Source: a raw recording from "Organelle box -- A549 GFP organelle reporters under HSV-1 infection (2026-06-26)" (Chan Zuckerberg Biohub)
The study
Live A549 human lung adenocarcinoma cells, each well carrying one GFP-tagged organelle marker, are filmed uninfected or infected with mCherry-tagged herpes simplex virus 1 (HSV-1) at MOI 3. With this marker there are 32 infected fields (wells B1, C1) and 9 uninfected fields (well A1); fields of one well may overlap and are not independent replicates.

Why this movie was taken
It is one infected field of a collection made to record organelle reporters with and without virus; it was not chosen for what it shows. Four panels show the same field. Top left: GFP-tagged NPM1, a nucleolus marker (maximum projection, which may not span the whole cell depth). Top right: label-free phase, one plane. Bottom left: the virus's mCherry, which fills infected cells, one plane. Bottom right: Hoechst (DNA), one plane. Spinning-disk confocal, 0.352 µm per pixel. Seven frames, at 0, 3, 6, 9, 12, 15 and 18 h after virus was added; cells can move, divide or detach unseen between frames. Fluorescence has fixed contrast, gamma 0.7, and may saturate; bleaching, drift and focus are uncorrected.

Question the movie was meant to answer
Do the NPM1 signal, DNA stain, viral mCherry and cell shape change over 18 h after virus is added, and if so, when and in which cells?

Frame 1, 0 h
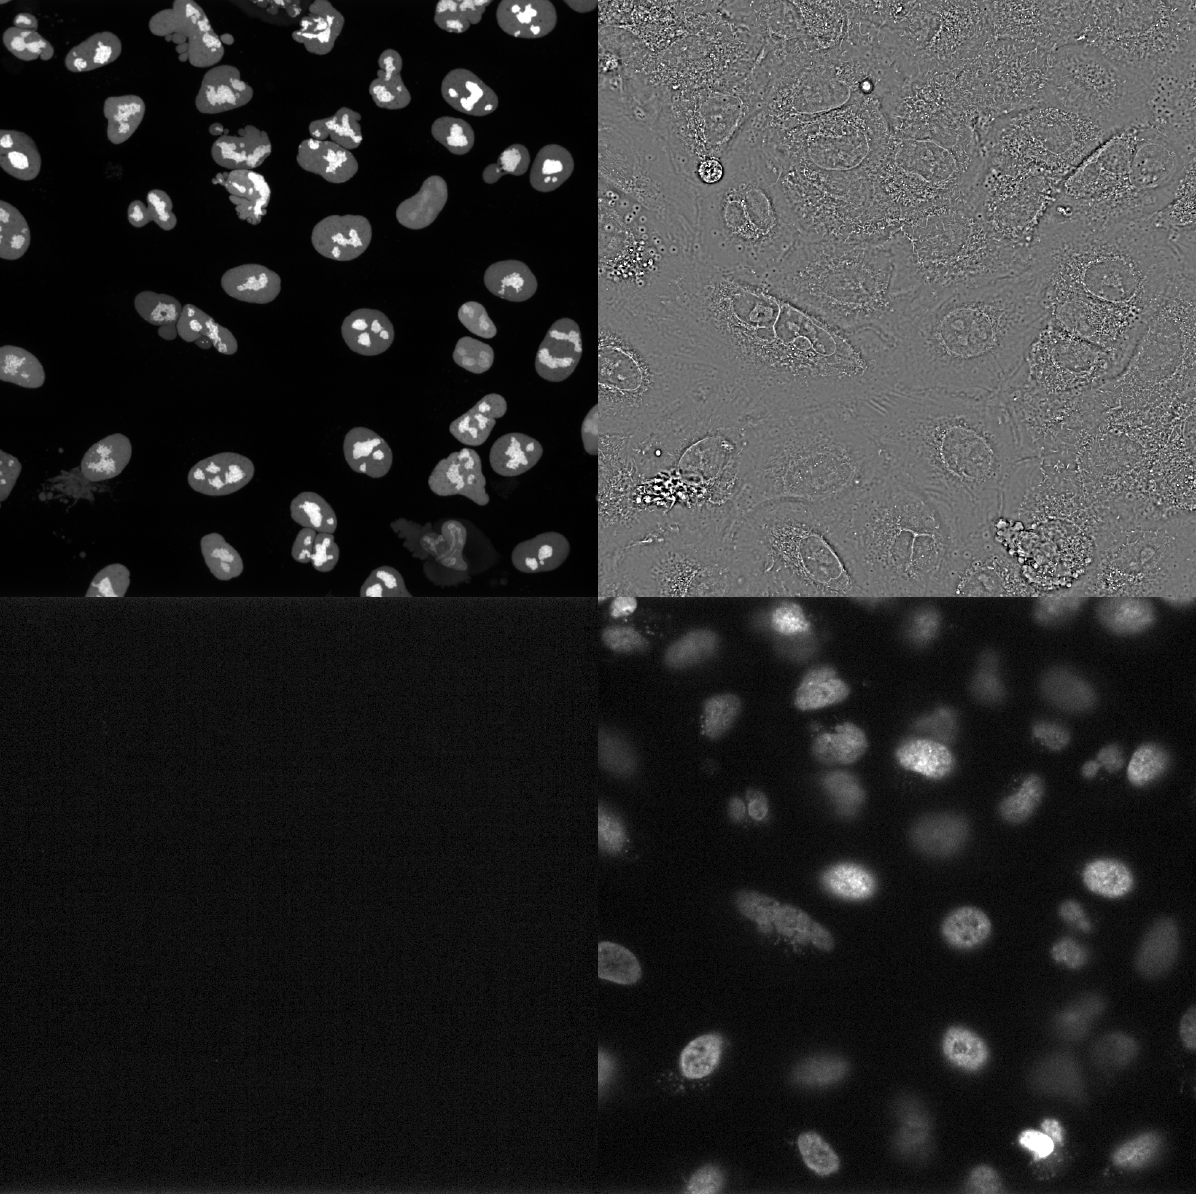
These A549 lung carcinoma cells carry GFP-NPM1, a protein of the nucleolus's outer granular component, where ribosomal subunits are assembled. Nucleoli are condensates held together by multivalent binding among NPM1, rRNA and ribosomal proteins (PMC4786410), and NPM1 exchanges with a nucleoplasmic pool, so its distribution reports on nucleolar organisation. HSV-1 also works in the nucleus: in other studies it builds DNA replication compartments there, pushes host chromatin aside (PMC6832731) and redistributes nucleolar proteins including NPM1 (PMC3019417). The experiment asks whether and when this happens here, with mCherry marking cells that express viral genes.

At 0 h no cell has detectable mCherry, as expected before viral expression; this doesn't tell us which cells have taken up virus. Most nuclei hold one to several bright, irregular NPM1 bodies over a dimmer nucleoplasm, and the cells are spread and flat in phase. The population is already uneven: many nuclei are lobed or fragmented, probably from faulty divisions in this cancer line, and a few have weak or poorly defined nucleoli. One cell low in the field has compact, intensely Hoechst-stained DNA with NPM1 along its folds, faint NPM1 in the cytoplasm and a coarse, blebbing edge. It is probably leaving an abnormal mitosis, since NPM1 coats mitotic chromosomes (PMC4032110) and uninfected cells of this experiment look similar just after division; dying is the alternative. These defects precede visible infection and shouldn't later be credited to the virus. Hoechst comes from one plane, so dim nuclei may simply be out of focus.

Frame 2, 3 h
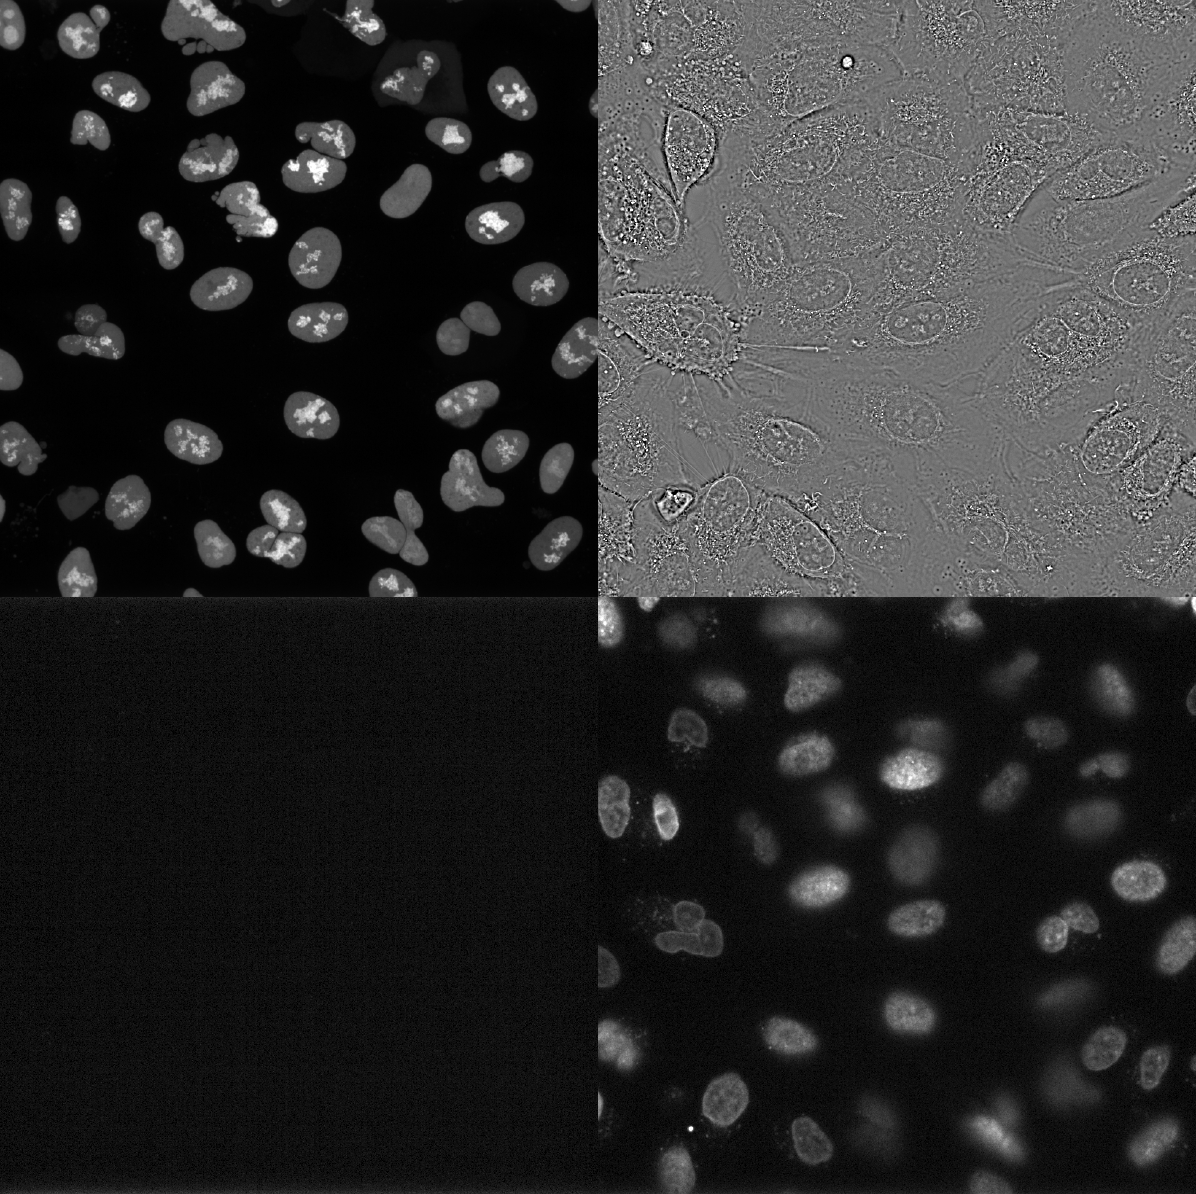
Many nucleoli are loosening before viral mCherry becomes detectable. NPM1 bodies that were compact and smooth-edged are now dimmer clusters of granules: the contrast between nucleoli and nucleoplasm falls from about 4.6 to 3.2 in the typical nucleus, while the nucleoplasm itself hardly changes. NPM1 may be binding less well within the granular component as rRNA synthesis or processing falters. Uninfected fields filmed in the same way keep compact nucleoli, with little or no matching loss of contrast, and two other infected fields loosen like this one. Hoechst, light and bleaching are therefore unlikely main causes; incoming virus, undetected early expression or something else in the inoculum could be. The response is uneven: some nucleoli remain compact, while the already weak ones are nearly uniform.

A cell with clustered nuclei has shifted and pulled in its edge, leaving retraction fibres. One cell near the top, and more faintly its neighbour, now has NPM1 throughout its cytoplasm. A leaky nuclear envelope is possible, but newly divided uninfected cells show the same while NPM1 is returning to the nucleus. Where the abnormally dividing cell lay, a spread cell now has a trilobed nucleus with faint nucleoli; if it is the same cell, it probably failed to separate its daughters.

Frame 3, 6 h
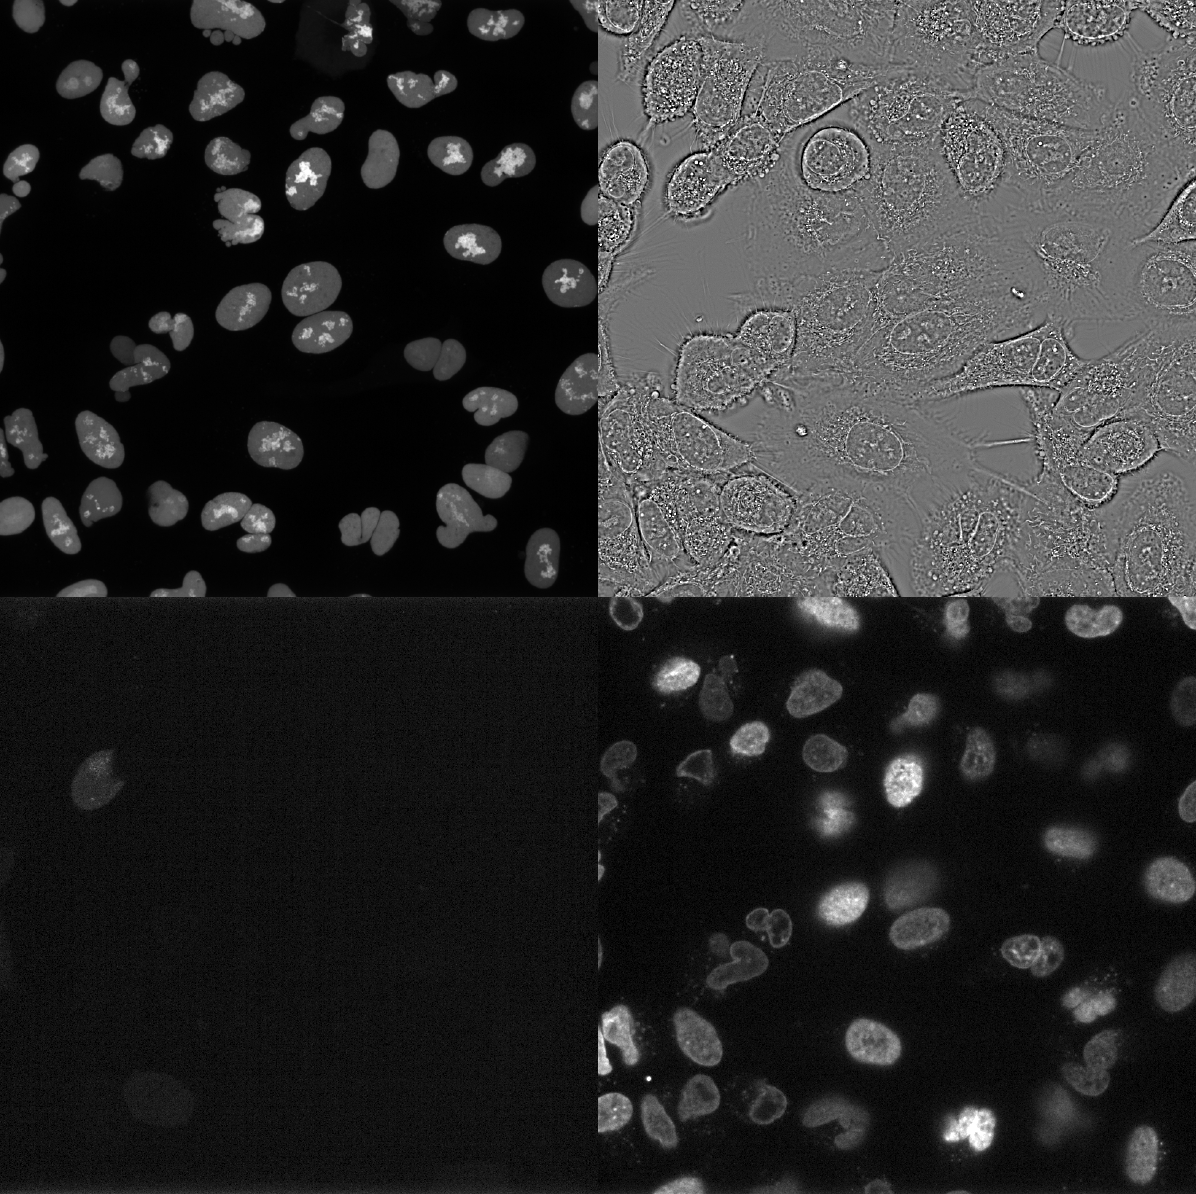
Viral gene expression has now become detectable in a few cells, and the two clearest show the nuclear changes expected of infection. mCherry fills a cell at upper left and, more faintly, one at lower left; fainter signals are cut off by the field edges. In both clear cells NPM1 is almost uniform through the nucleus, with only small or ill-defined remnants of nucleoli, and Hoechst outlines a darker interior. That fits NPM1 leaving the granular component while growing replication compartments press chromatin outward, though compartments are not labelled and one optical plane through a rounded cell can also look rimmed.

Both cells have rounded, probably as adhesion and cytoskeleton change. Several mCherry-negative neighbours have also rounded or retracted, opening gaps, whereas uninfected fields are still filling in at this time. These neighbours are thus probably at an earlier stage of infection or responding to infected cells or the inoculum, rather than to imaging. Diffuse NPM1 alone doesn't identify infection: a trinucleate cell has lost its remaining nucleoli without detectable mCherry, perhaps because a faulty division left it unable to rebuild them. The lobed cell near the top that had cytoplasmic NPM1 at 3 h has cleared it, so that release was reversible. Elsewhere granular or compact nucleoli persist, so the loosening at 3 h did not progress uniformly to dispersal.

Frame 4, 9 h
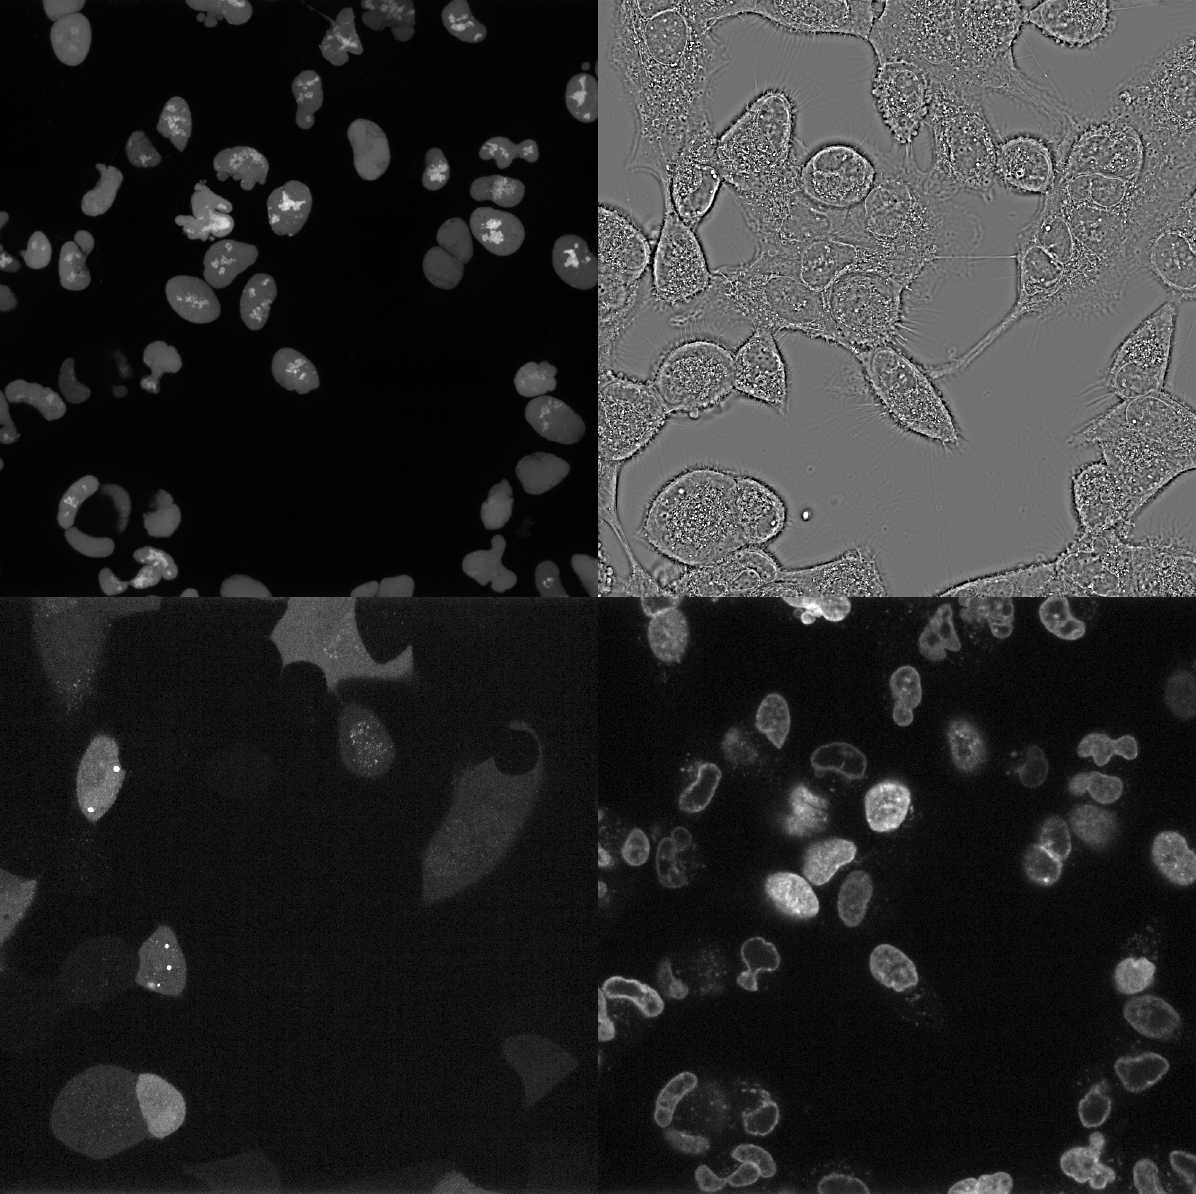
Viral gene expression has spread from a few cells to many, and nucleolar collapse increasingly tracks it. The two clearest cells from 6 h have brightened, consistent with accumulating viral product; their NPM1 stays dispersed and Hoechst still outlines a darker interior. Several newly positive cells look similar, probably as NPM1 loses its rRNA-rich scaffold and replication compartments displace chromatin. The coupling is not strict: a spread positive cell near the top keeps granular nucleoli, so NPM1 dispersal can lag behind viral expression. The central mCherry-negative group mostly retains nucleoli and filled Hoechst nuclei, arguing against progressive bleaching as the main cause of dispersal.

Cells have withdrawn from much of the surface. A spindle-shaped cell without detectable mCherry keeps its nucleoli, so retraction need not follow nucleolar loss. At lower left, a large positive cell encloses several nuclei around a clear centre: virus-driven fusion is possible, but pre-existing multinucleation is equally plausible. A few bright mCherry dots in two cells may be aggregates or lysosomes.

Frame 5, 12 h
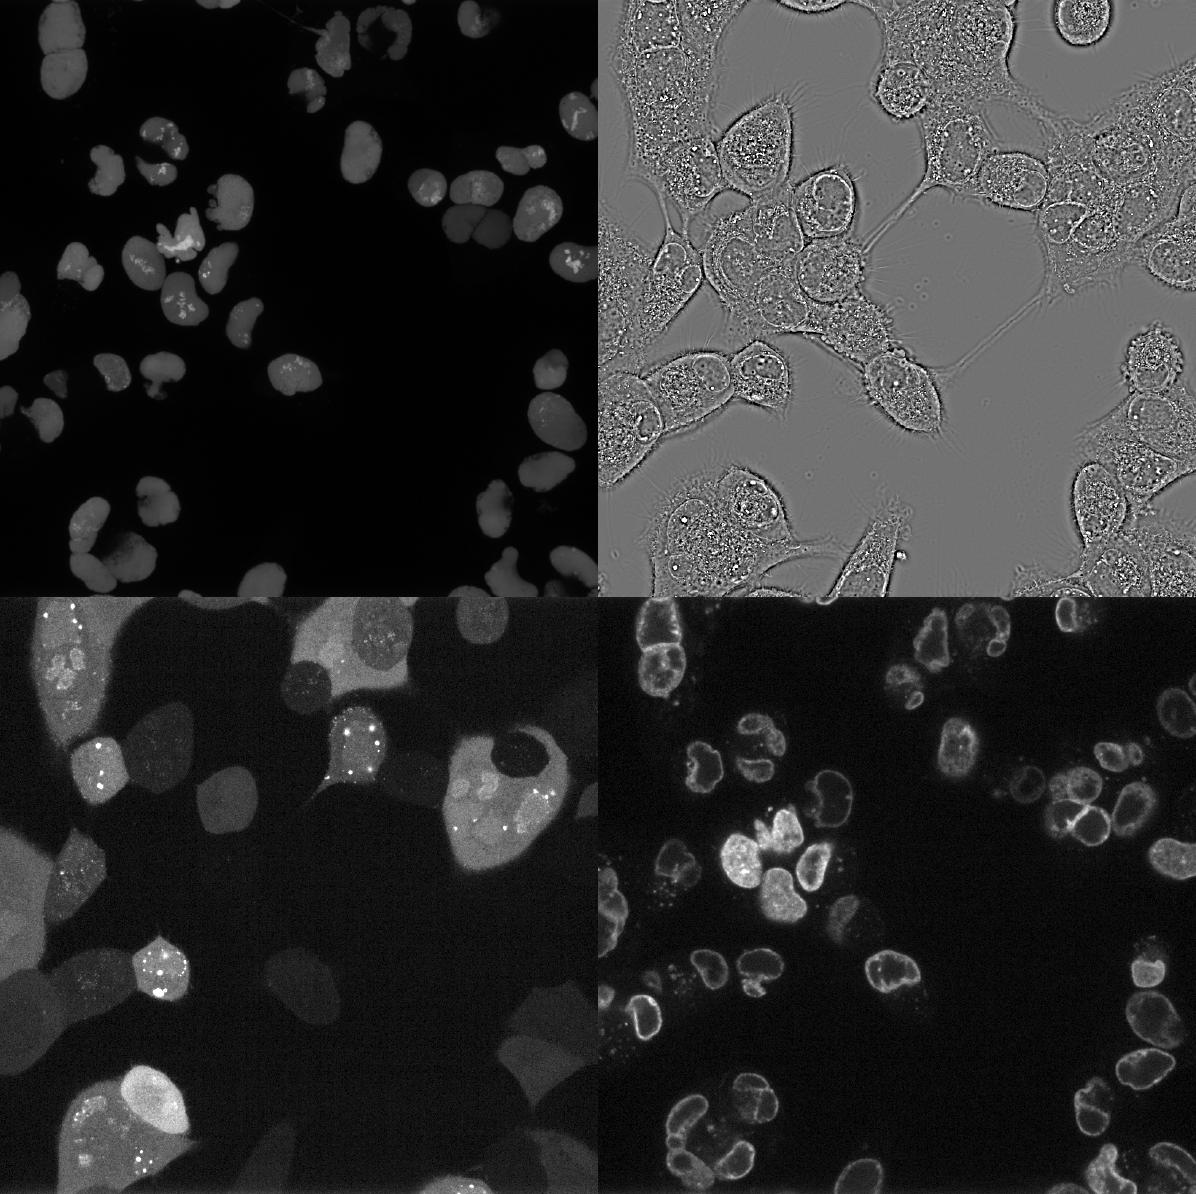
Infection now reaches most of this field, with about four nuclei in five lying in detectable mCherry, up from about half at 9 h, and several bright cells appear to have entered a later nuclear stage. In the two-nucleus cell in the top left corner, distinct from the cell positive there at 6 h, and in two multinucleate cells, mCherry that was nearly even at 9 h now forms brighter patches in nuclei. In the top left cell the patches match gaps in the Hoechst-stained chromatin, so viral product is probably accumulating in or around replication compartments. The two cells that were positive first show no such clear patches, so time since visible expression does not alone set this stage. Cytoplasmic mCherry dots have also multiplied; they could be assembly sites, aggregates or lysosomes.

Two cells show the course of the nuclear change. The central spindle-shaped cell has gained faint mCherry, while its chromatin has moved to the rim and its nucleoli have shrunk to specks. A rounded cell above it already had rimmed chromatin and granular NPM1 at 9 h; its NPM1 is now nearly uniform, suggesting that chromatin displacement can precede full nucleolar dispersal. The central mCherry-negative cluster still retains nucleoli and mostly filled nuclei.

The lower-left multinucleate cell has respread, so rounding is reversible.

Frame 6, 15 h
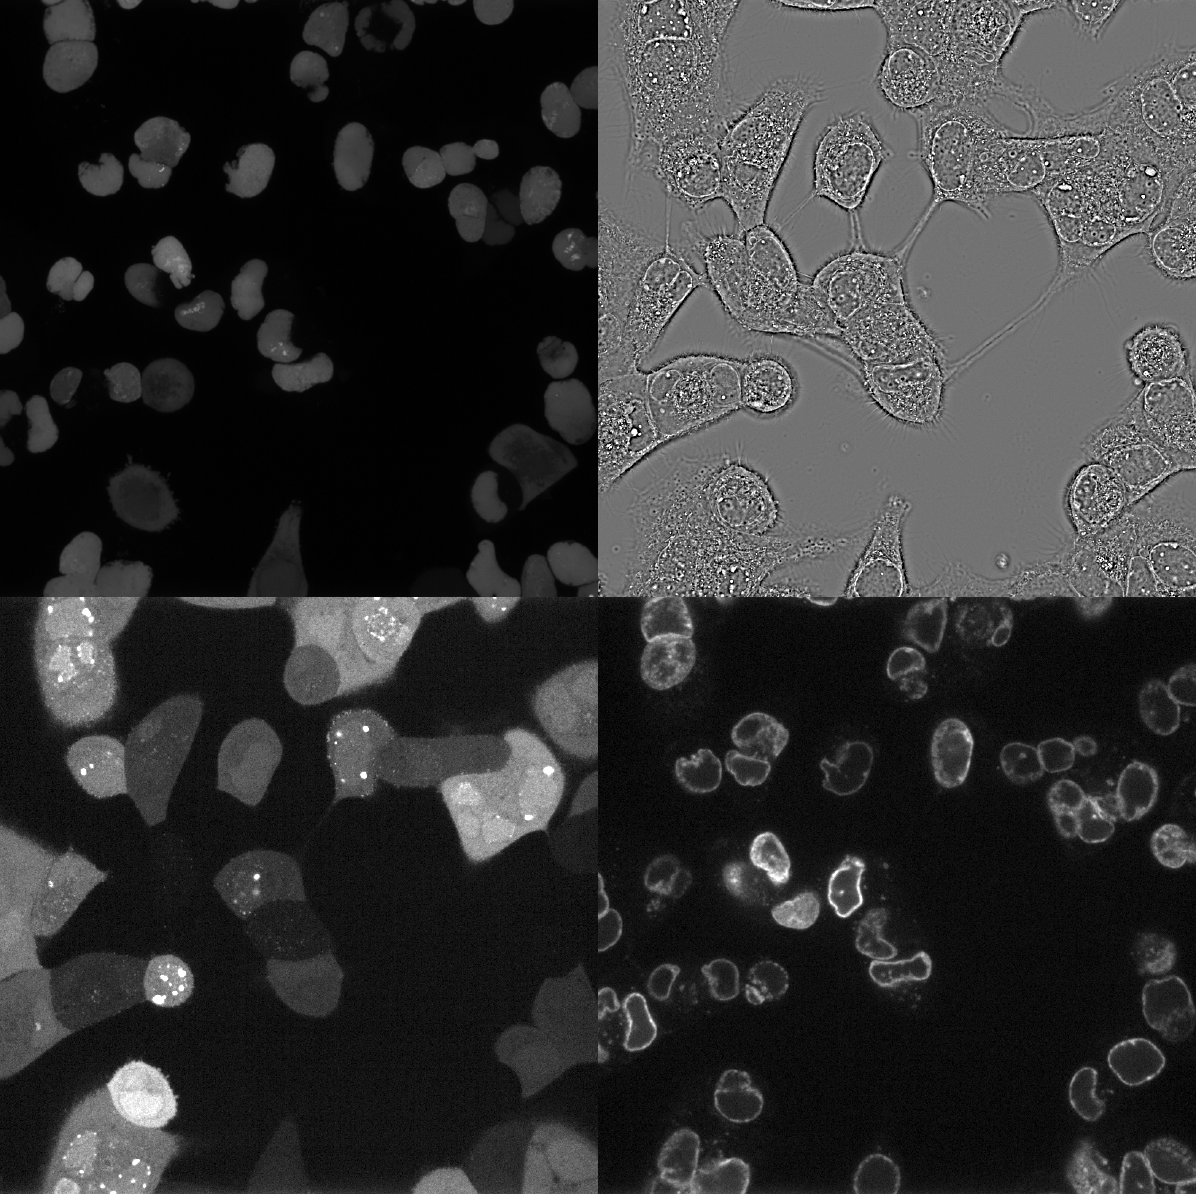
NPM1 is now escaping whole nuclei, not only nucleoli. In two rounded, mCherry-bright cells toward the lower left, and in an angular cell at lower right and a spindle-shaped cell at the bottom that are only faintly positive, NPM1 that was nuclear at 12 h now fills the cell. Hoechst still outlines the nucleus, although it is lumpy in one rounded cell, so this is not ordinary mitotic release. A leaky nuclear envelope, altered transport or early death could explain it. Because faint cells do it too, mCherry level does not set its timing.

Infection has also reached the central cluster that held out at 12 h. One nucleus has lost its nucleoli and now has a sharp chromatin rim, and its cell has gained mCherry and bright dots. A neighbour still mCherry-negative keeps NPM1 bodies and filled chromatin. This contrast strengthens the link between viral expression and nuclear remodelling.

In the top-left two-nucleus cell and the right multinucleate cell, mCherry has risen about one and a half times in nuclei and cytoplasm together, with nuclei still some 20–40% brighter. Its patches are becoming more even and fill more of each nucleus, as expected if replication compartments enlarge and merge. The isolated oval cell's nucleus has begun to stand out too.

